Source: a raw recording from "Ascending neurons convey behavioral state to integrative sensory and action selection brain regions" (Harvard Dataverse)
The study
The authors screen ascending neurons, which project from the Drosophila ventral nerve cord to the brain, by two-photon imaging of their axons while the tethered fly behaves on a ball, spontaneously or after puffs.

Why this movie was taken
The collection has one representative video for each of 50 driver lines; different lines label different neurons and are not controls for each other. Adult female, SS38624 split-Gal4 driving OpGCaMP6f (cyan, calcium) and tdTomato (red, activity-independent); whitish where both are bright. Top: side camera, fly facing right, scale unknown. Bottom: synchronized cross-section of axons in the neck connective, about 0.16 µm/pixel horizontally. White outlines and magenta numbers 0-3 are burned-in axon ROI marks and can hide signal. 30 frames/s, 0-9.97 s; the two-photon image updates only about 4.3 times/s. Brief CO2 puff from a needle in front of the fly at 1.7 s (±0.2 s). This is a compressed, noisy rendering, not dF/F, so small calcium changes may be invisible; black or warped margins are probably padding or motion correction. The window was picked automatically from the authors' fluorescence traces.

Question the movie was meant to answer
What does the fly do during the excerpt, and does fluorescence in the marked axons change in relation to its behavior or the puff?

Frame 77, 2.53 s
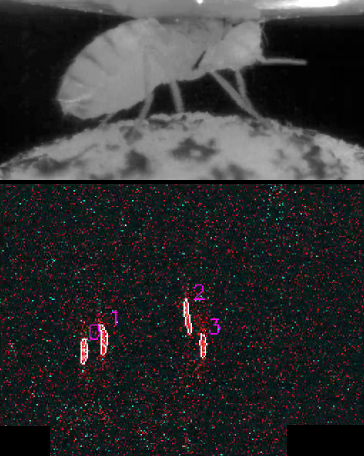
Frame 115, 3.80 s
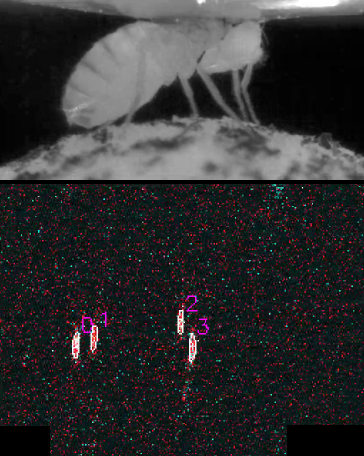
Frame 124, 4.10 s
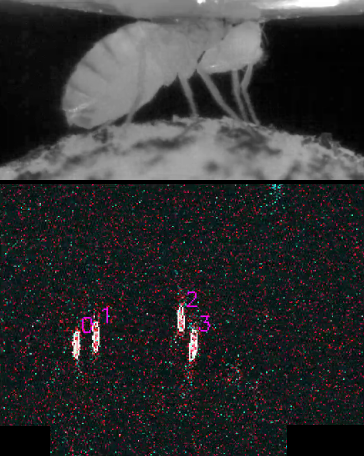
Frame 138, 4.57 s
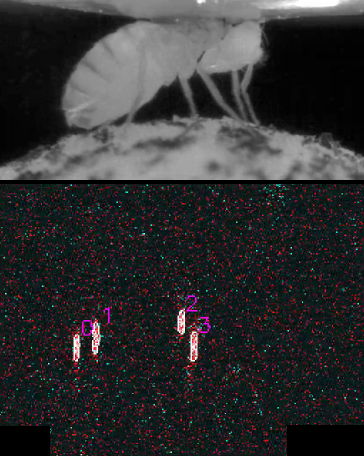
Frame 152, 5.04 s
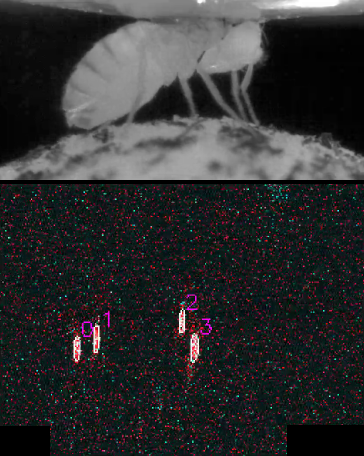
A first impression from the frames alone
Axon calcium rises after the retreat ends, not during walking, the puff or most of the backing. Frames: the interiors of axons 0-3 are dominated by tdTomato through 1.97 s. They are still largely so at 2.83 and 3.10 s, when the fly finishes backing. OpGCaMP6f is then clearly raised in axons 0 and 3, and less in axon 2, at 3.40 s, and in all four by 3.97-4.10 s, while tdTomato does not grow. Established: OpGCaMP6f reports calcium and tdTomato does not. Inference: the neurons are driven by the stop, the newly loaded standing posture, or release from inhibition during stepping. A delayed puff effect or slow summation of input during backing remains possible. Neurons that turn on when movement ends would tell the brain that the body is now still.

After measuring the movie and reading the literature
Ascending axons light up as the fly stops
In one recording of one fly, with one stop, four nerve fibres running from body to brain stayed dim while it walked and backed away from a puff, brightened as it came to a halt, and then faded partly, but not fully, while it went on standing.

Not testable here, and needed for the claim: other stops, puffs to a standing fly, and other flies of this line. Everything below is 1 stop in 1 fly, with 4 of 4 marked axons agreeing.

The fly walks, receives a puff at about 1.7 s, backs from 1.8 to about 3.03 s and stops: last ball shift 3.13 s, legs settled by about 3.3 s. It then stands.

The observation holds. Green in the axons is the same in walking (116±9) and backing (116±4), then 150 at 3.40 s and 185 at 3.87 s, ten baseline standard deviations up. Axons 0 and 3 lead; 1 and 2 are unclear at 3.40 s. Core pixels that avoid the drawn outlines give z 12.7 and an onset of 3.05 s (2.85-3.25). Outside the outlines green also rises in axons 0, 2 and 3 at 3.87 s, but not clearly in axon 1 (z 1.2). Halo red moves little (39.6 to 41.5). Interior red is nearly saturated and so a weak control.

The later course was not noted by the first reader. Core green falls from 168 to 91 by 6 s, recovers to 131 at 7.4 s without obvious movement, touches 78 at 8.1 s and then stays at 83-119. It remains above baseline (z>2) in 28 of 29 images, at about a third of the peak at the end. So there is a peak at the stop and a weaker part that lasts. A short pulse fits best (R2 0.73), but the end of backing (0.66) and sustained rest (0.53) are not far behind, and the pulse needs a half-life of 2.9 s, outside the authors' range. The title's 'after the retreat ends' is too firm: at 4.3 images per second onset cannot be separated from the last step.

Could the rendering cause it? The window was picked from the fluorescence traces, so a large change somewhere is expected by selection; its coincidence with the only stop could be chance. Compression, contrast and ROI marks limit amplitudes. Background green is steady, and the shift of the axons in the image precedes the rise, so motion or display is unlikely.

Other lines serve only as checks: the measure catches a puff response within 0.25 s and activity around walking onset; 1 of 4 brightens at a stop, with proboscis extensions.

The source paper already describes rest-encoding ascending neurons, with a triggered average at rest onset for SS27485; SS38624 is not discussed in its text but is probably plotted. Brake neurons are tied to some halts. What remains is one more line with a rest-onset-like signal; cause and mechanism are untested. Aligning the archived dF/F of SS38624 to spontaneous stops, and to puffs given while standing, would settle it.

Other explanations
Delayed or arousal effect of the puff (about 17%): for, the rise follows it by 1.3-1.5 s and there is only one puff; against, no change for the first 1.2 s, while another line rises within 0.25 s of its puff. A slow delay is not excluded.
Input late in, or summed over, backing (about 10%): for, the onset interval begins before the last step, the 'end of backing' fit is 0.66, and axon 3 is up at 3.17 s; against, green is flat at 116±4 through backing and climbs mainly after the ball stops.
Particular post-retreat posture or load rather than stopping (about 10%): for, the new stance and the creep that fades by about 6 s as green falls; against, green recovers at 7.4 s with no matching posture change. Not separable with one stop.
Motion, focus or display artefact (about 3%): for, axon position shifts in the image, interior red saturates and halo red rises slightly; against, the position shift is in place during backing while green is flat, ROI area is not raised at onset, background green stays at 25-29, and the unlabelled green patch does not follow.
Braking neurons: not excluded; no SS38624 anatomy available.

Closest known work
Nearest: PMC10076225 (opened), SS27485 rest ANs, predicted by resting epochs, with a triggered average at rest onset. Same: ascending calcium signal at the walk-to-rest change, same method. Left as new: only that one SS38624 recording shows it, with a peak larger than the later level; since a sustained part remains, it may be the same kind of rest signal.
PMC11446846 (opened, passages): Brake ascending neurons drive halting; native activity occurs in only a subset of halts, with ball-pushing or grooming. No grooming is seen here; identity with SS38624 unknown.
PMC6197219 (opened, passages): moonwalker ascending neurons in the neck connective; the passages read gave no stop signal.
PMC13009157 (opened, passages): hair-plate proprioceptors, calcium higher in walking and grooming than in adjacent rest; opposite sign, sensory neurons.
PMC7821901 (not opened, abstract only): mouse V2a neurons excited at locomotor arrest.
PMC11759409 (opened): lists the ascending-neuron split-Gal4 set; no passage on SS38624 returned.

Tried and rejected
My first version said the signal comes near baseline and does not track stillness; the core values of a check show it stays above baseline in 28 of 29 images, so this is withdrawn. First segmentation on white outlines failed in most images, replaced in a check. First ball-motion script failed, redone; shifts at ±22 px are clipped, so only direction is used at high speed. Exponential fit with free floor did not converge and the one to the pre-stop floor is not relied on. Outline contamination tested with deeper core and outside halo. Small frame-difference peaks after 3.4 s, and the one near 8.67 s, look like compression refreshes. Searches found no report of a stop transient in this line.

